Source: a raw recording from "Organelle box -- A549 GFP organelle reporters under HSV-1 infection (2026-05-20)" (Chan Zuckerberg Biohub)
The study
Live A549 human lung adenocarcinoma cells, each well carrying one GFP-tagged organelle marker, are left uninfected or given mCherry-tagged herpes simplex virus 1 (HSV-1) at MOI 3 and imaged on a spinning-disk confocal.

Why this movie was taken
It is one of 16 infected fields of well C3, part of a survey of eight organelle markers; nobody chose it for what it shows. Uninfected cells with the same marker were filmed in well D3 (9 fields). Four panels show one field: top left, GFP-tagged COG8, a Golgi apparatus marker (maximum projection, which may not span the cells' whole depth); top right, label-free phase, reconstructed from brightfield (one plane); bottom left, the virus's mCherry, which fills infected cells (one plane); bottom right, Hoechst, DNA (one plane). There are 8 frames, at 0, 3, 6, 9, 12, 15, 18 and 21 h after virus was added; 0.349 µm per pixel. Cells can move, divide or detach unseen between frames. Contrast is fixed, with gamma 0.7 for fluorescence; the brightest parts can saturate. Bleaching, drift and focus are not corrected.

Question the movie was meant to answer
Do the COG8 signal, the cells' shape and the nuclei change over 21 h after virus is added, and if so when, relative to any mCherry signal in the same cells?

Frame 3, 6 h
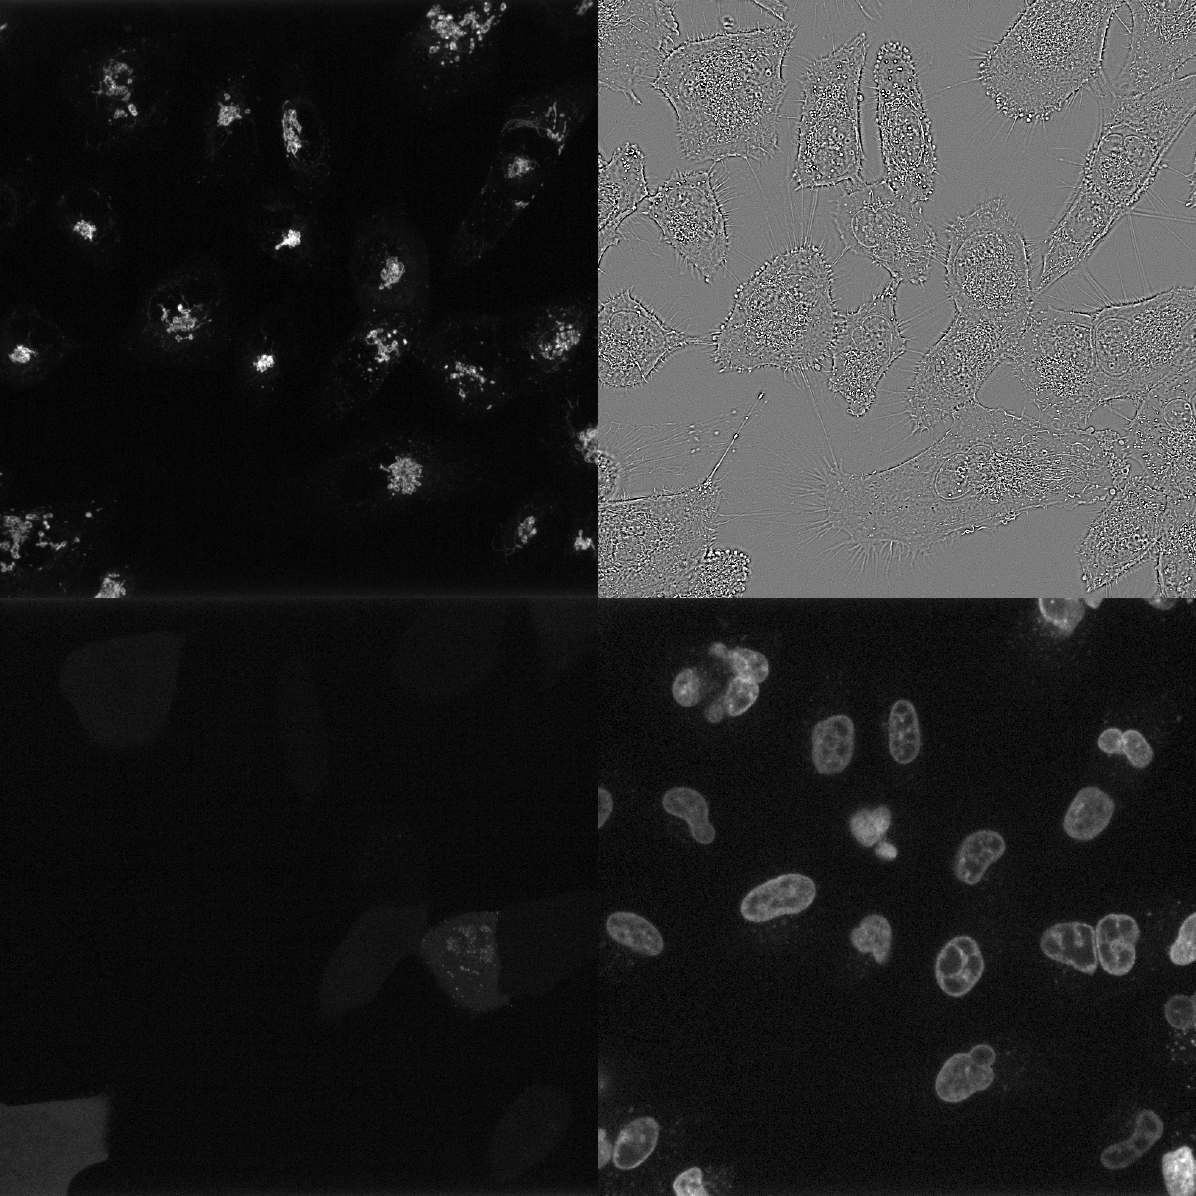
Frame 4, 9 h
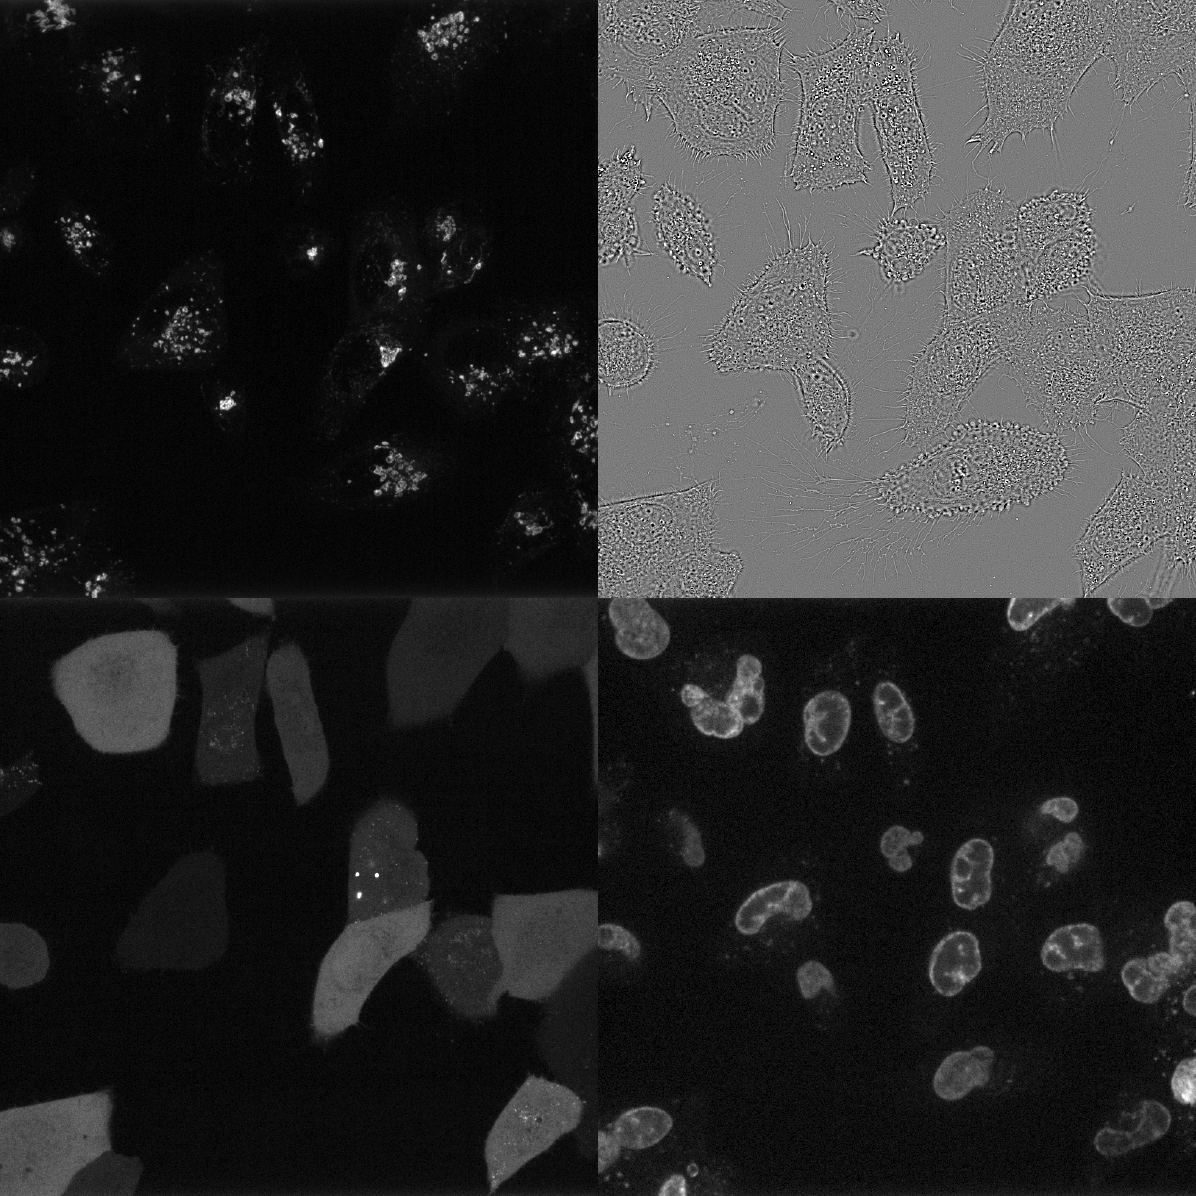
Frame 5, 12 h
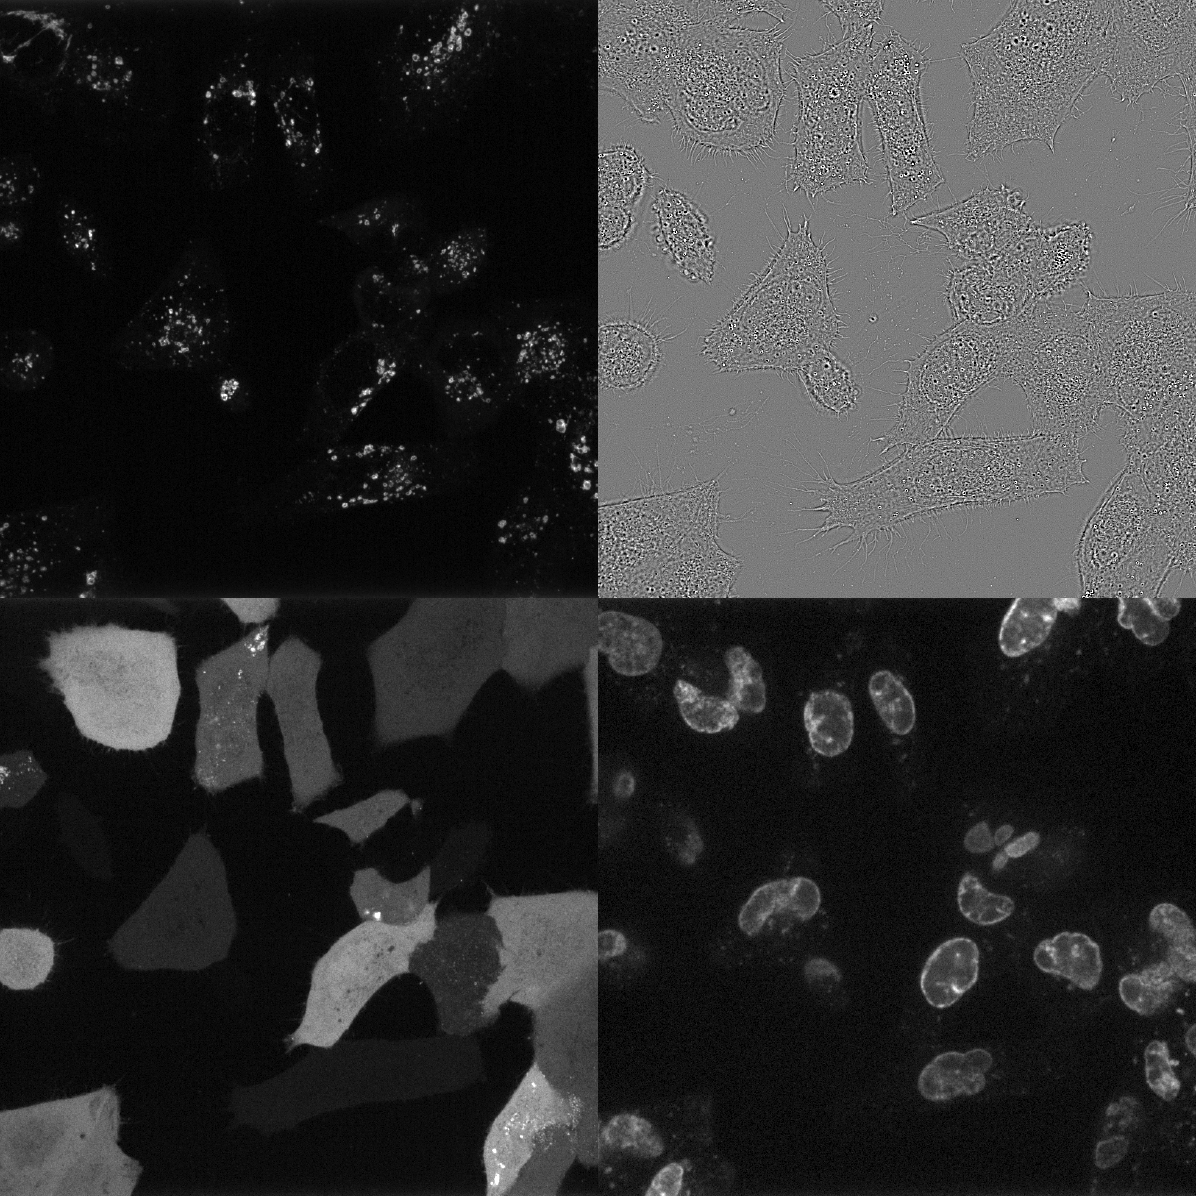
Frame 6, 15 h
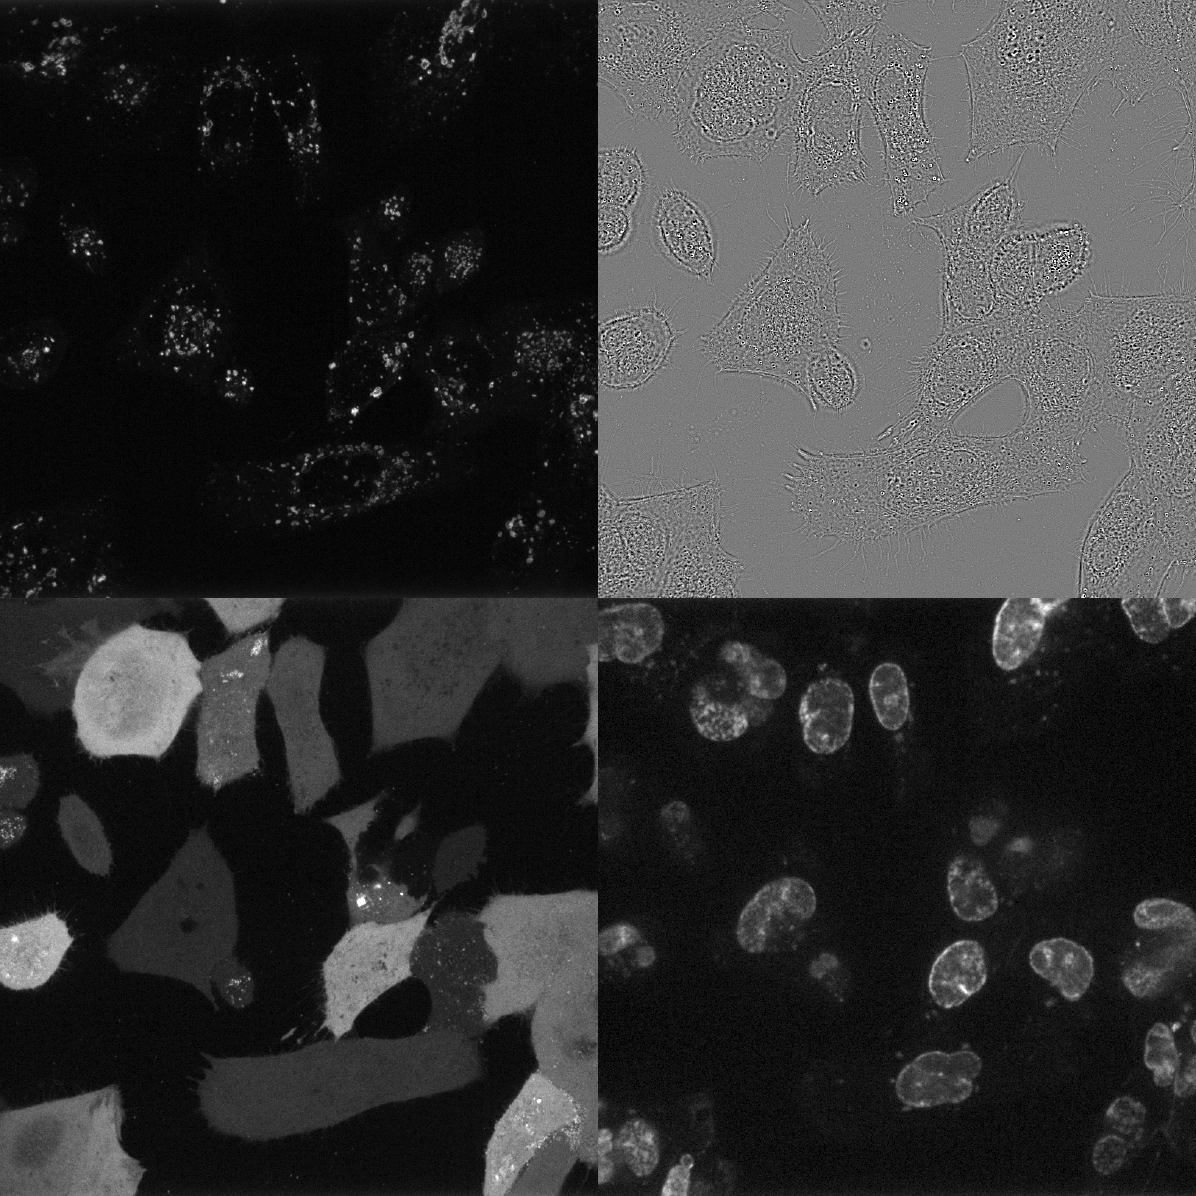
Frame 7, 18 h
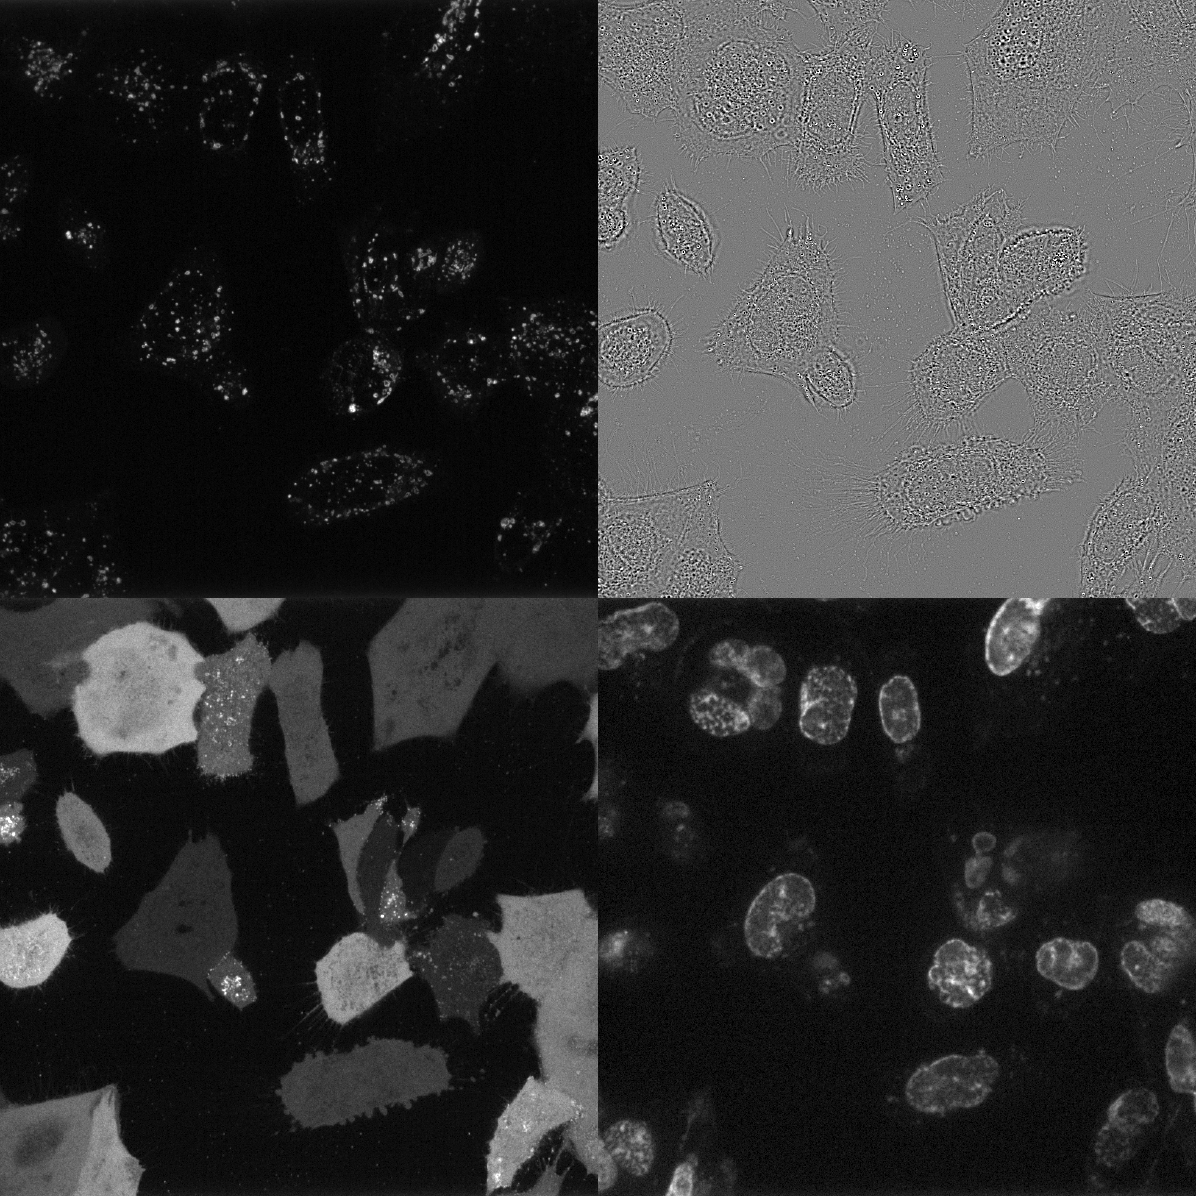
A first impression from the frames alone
Early reporter onset does not predict final reporter level: early cells plateau low and late cells overtake them. Seen: the granular right-hand cell is clearly brighter than its elongated neighbour at 6 h, but from 9 h the elongated cell outshines it and it stays dim to 21 h. The triangular cell is positive by 9 h and stays low for 12 h, while the left spindle goes from a trace at 12 h to among the brighter cells at 18-21 h. Known: HSV-1 gene expression varies greatly between single cells. Inference: onset and output may be set separately, for example by genome dose for onset and by restriction, mRNA decay or reporter turnover for output. The low plateaus may be stalled infections, yet these cells still lose compact Golgi.

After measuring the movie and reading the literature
First cells to glow not always brightest later
In one filmed group of herpes-infected lung cells, a cell that was among the first to make the virus's red marker stayed dim, and a neighbour that was dimmer at 6 hours became five times brighter than it; across 17 early cells, however, final brightness ranged from low to high, so starting early does not mean staying dim.

Tests that decide the cause could not be run: there is no mCherry z-stack, no faster tracking and no stain for early or late viral proteins. The count also goes against the title: only 2 of 17 tracked early cells plateau low, and most early pairs keep their order (17 of 54 reverse, 8 of them because of one cell).

What is real is a striking pair. The granular right-hand cell already shows a trace of the virus's red reporter at 3 h, reaches 112 units at 6 h, and stays at 169-181 from 9 to 21 h. Its elongated neighbour is at 39 at 6 h, 584 at 9 h and 880-1183 later. The left spindle, barely visible at 12 h, reaches 1180. The triangular cell is dim, but undetectable at 6 h, so it is late-to-middle rather than early. Saturation, area and bright granules do not account for the pair, and both nuclei can be followed. The reporter is one optical plane; a thickness contribution cannot be fully excluded. Display gamma was undone, and the maximum projection applies only to GFP.

Over four fields of one well, 17 cells detectable at 6 h finish at 177-1726; 12 cells undetected at 9 h finish at 60-1931, and 9 of them pass at least one early cell. In the early cells, level at 6 h shows no clear relation to level at 21 h (rho 0.20, wide interval), while 9 h and 12 h levels do (0.77, 0.84). These cells were hand-picked, with late bright ones favoured, so the numbers describe and do not estimate the population. The one uninfected field opened has no such signal.

The best reading is ordinary HSV-1 variability. Published single-cell work finds lag, rate and total each variable, with about 10% of cells slowing or stopping, largely after division; states that onset does not always indicate level though they correlate; and finds relative brightness mostly maintained. The present cells fit that: mostly maintained, with exceptions. Second-round infection may help late cells become bright (secondary waves), but that is inference.

The dim granular and triangular cells still end with scattered Golgi, so low reporter does not mean no host effect. I withdraw the stronger claim that the granular cell scatters first: its neighbour had loosened equally by 6 h, re-compacted at 9 h and matched it at 12 h. The proposed mechanisms remain untested. The dataset has no paper. The finding is a true example of a known behaviour.

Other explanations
1. Single-plane sampling or thickness: could contribute. mCherry is one plane, with no z-stack in the dataset, so the decisive test cannot be run. Against: 5-fold gap, similar areas, both nuclei in plane, stable 9-21 h. About 7%.
2. Swapped cells: nuclei and neighbours can be followed, but frames are 3 h apart. About 4%.
3. Second-round, higher-dose infection making late cells bright: secondary waves are published (PMC6570482); but 5 of 12 late cells stay below the early median. Likely partial contributor, about 40%, compatible with the main explanation; untested.
4. Division after onset stopping expression: published cause; no mitosis of the granular cell seen, could be missed. About 10%.
5. Faster progression truncating the reporter in the granular cell: weak. At 6 h both cells' Golgi had loosened to a similar degree and at 12 h they match. About 10%.
6. Stalled or abortive infection: low plateau fits; Golgi scatter and chromatin change argue against a very early block; no late viral marker. About 20%.
7. Selection by eye: explains the strength of the title's rule, not the crossing pair itself.

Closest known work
NEAREST: PMC5671993 (Ralph 2017; opened, passages read): mCherry HSV-1, Vero, MOI 5, single-cell traces; onset spread over 3 h; onset 'is not always indicative of the levels of expression', though the two correlate (Supplementary Figure 3, not viewed; its mention suggests this exact comparison). Same question; differs in cell type, nuclear reporter and shorter recording. Left as new: only the setting - A549, MOI 3, 21 h, Golgi marker.
PMC5676043 (Drayman 2017; opened, passages read): lag, slope and total per cell, all variable; about 10% slow or stop, mostly with division. Closest to the stalled cell; H1299, CFP, 12 h.
PMC5161387 (Cohen & Kobiler 2016; opened, passages read): relative brightness mostly maintained; under 10% switch between extreme groups at MOI 100, less distinct at MOI 10. Opposite emphasis, but agrees with most pairs here keeping order.
PMC6570482 (Drayman 2019; opened, passages read): varied timing and rate, secondary waves, abortive cells; ICP4-YFP fibroblasts.
PMC10901367 (2024; opened, passages read): early-marker onset weakly predicts late-marker onset (R2 0.22-0.23); timing, not level.
PMC7948757 (opened, passages read): Golgi fragmentation against reporter stage, not level.

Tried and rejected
Saturation, background, area, granules (at most 9% of the signal), focus and swap do not explain the crossing pair.
Rejected: triangular cell as 'early' (undetectable at 6 h); 'early means low' (2 of 17); 'earlier half-time means lower final level' (rho 0.36, P 0.03, n 37, biased by deliberate choice of bright late cells; 0.13, P 0.67 in the main field).
Withdrawn from my first draft: that the granular cell's Golgi disperses earlier than its neighbour's. At 6 h the two are alike and the order depends on the box used (largest piece 77 vs 68%; 74 vs 85%). At 9 h they differ (35-45 vs 100%) because the neighbour re-compacts; at 12 h they match (32 vs 34%). The 'arch' Golgi box holds two overlapping cells and is not used.
Three poorly tracked cells and the merged 15 h masks were dropped.
Not runnable: z-stack mCherry, 15-30 min tracking, ICP4/ICP8/glycoprotein staining.

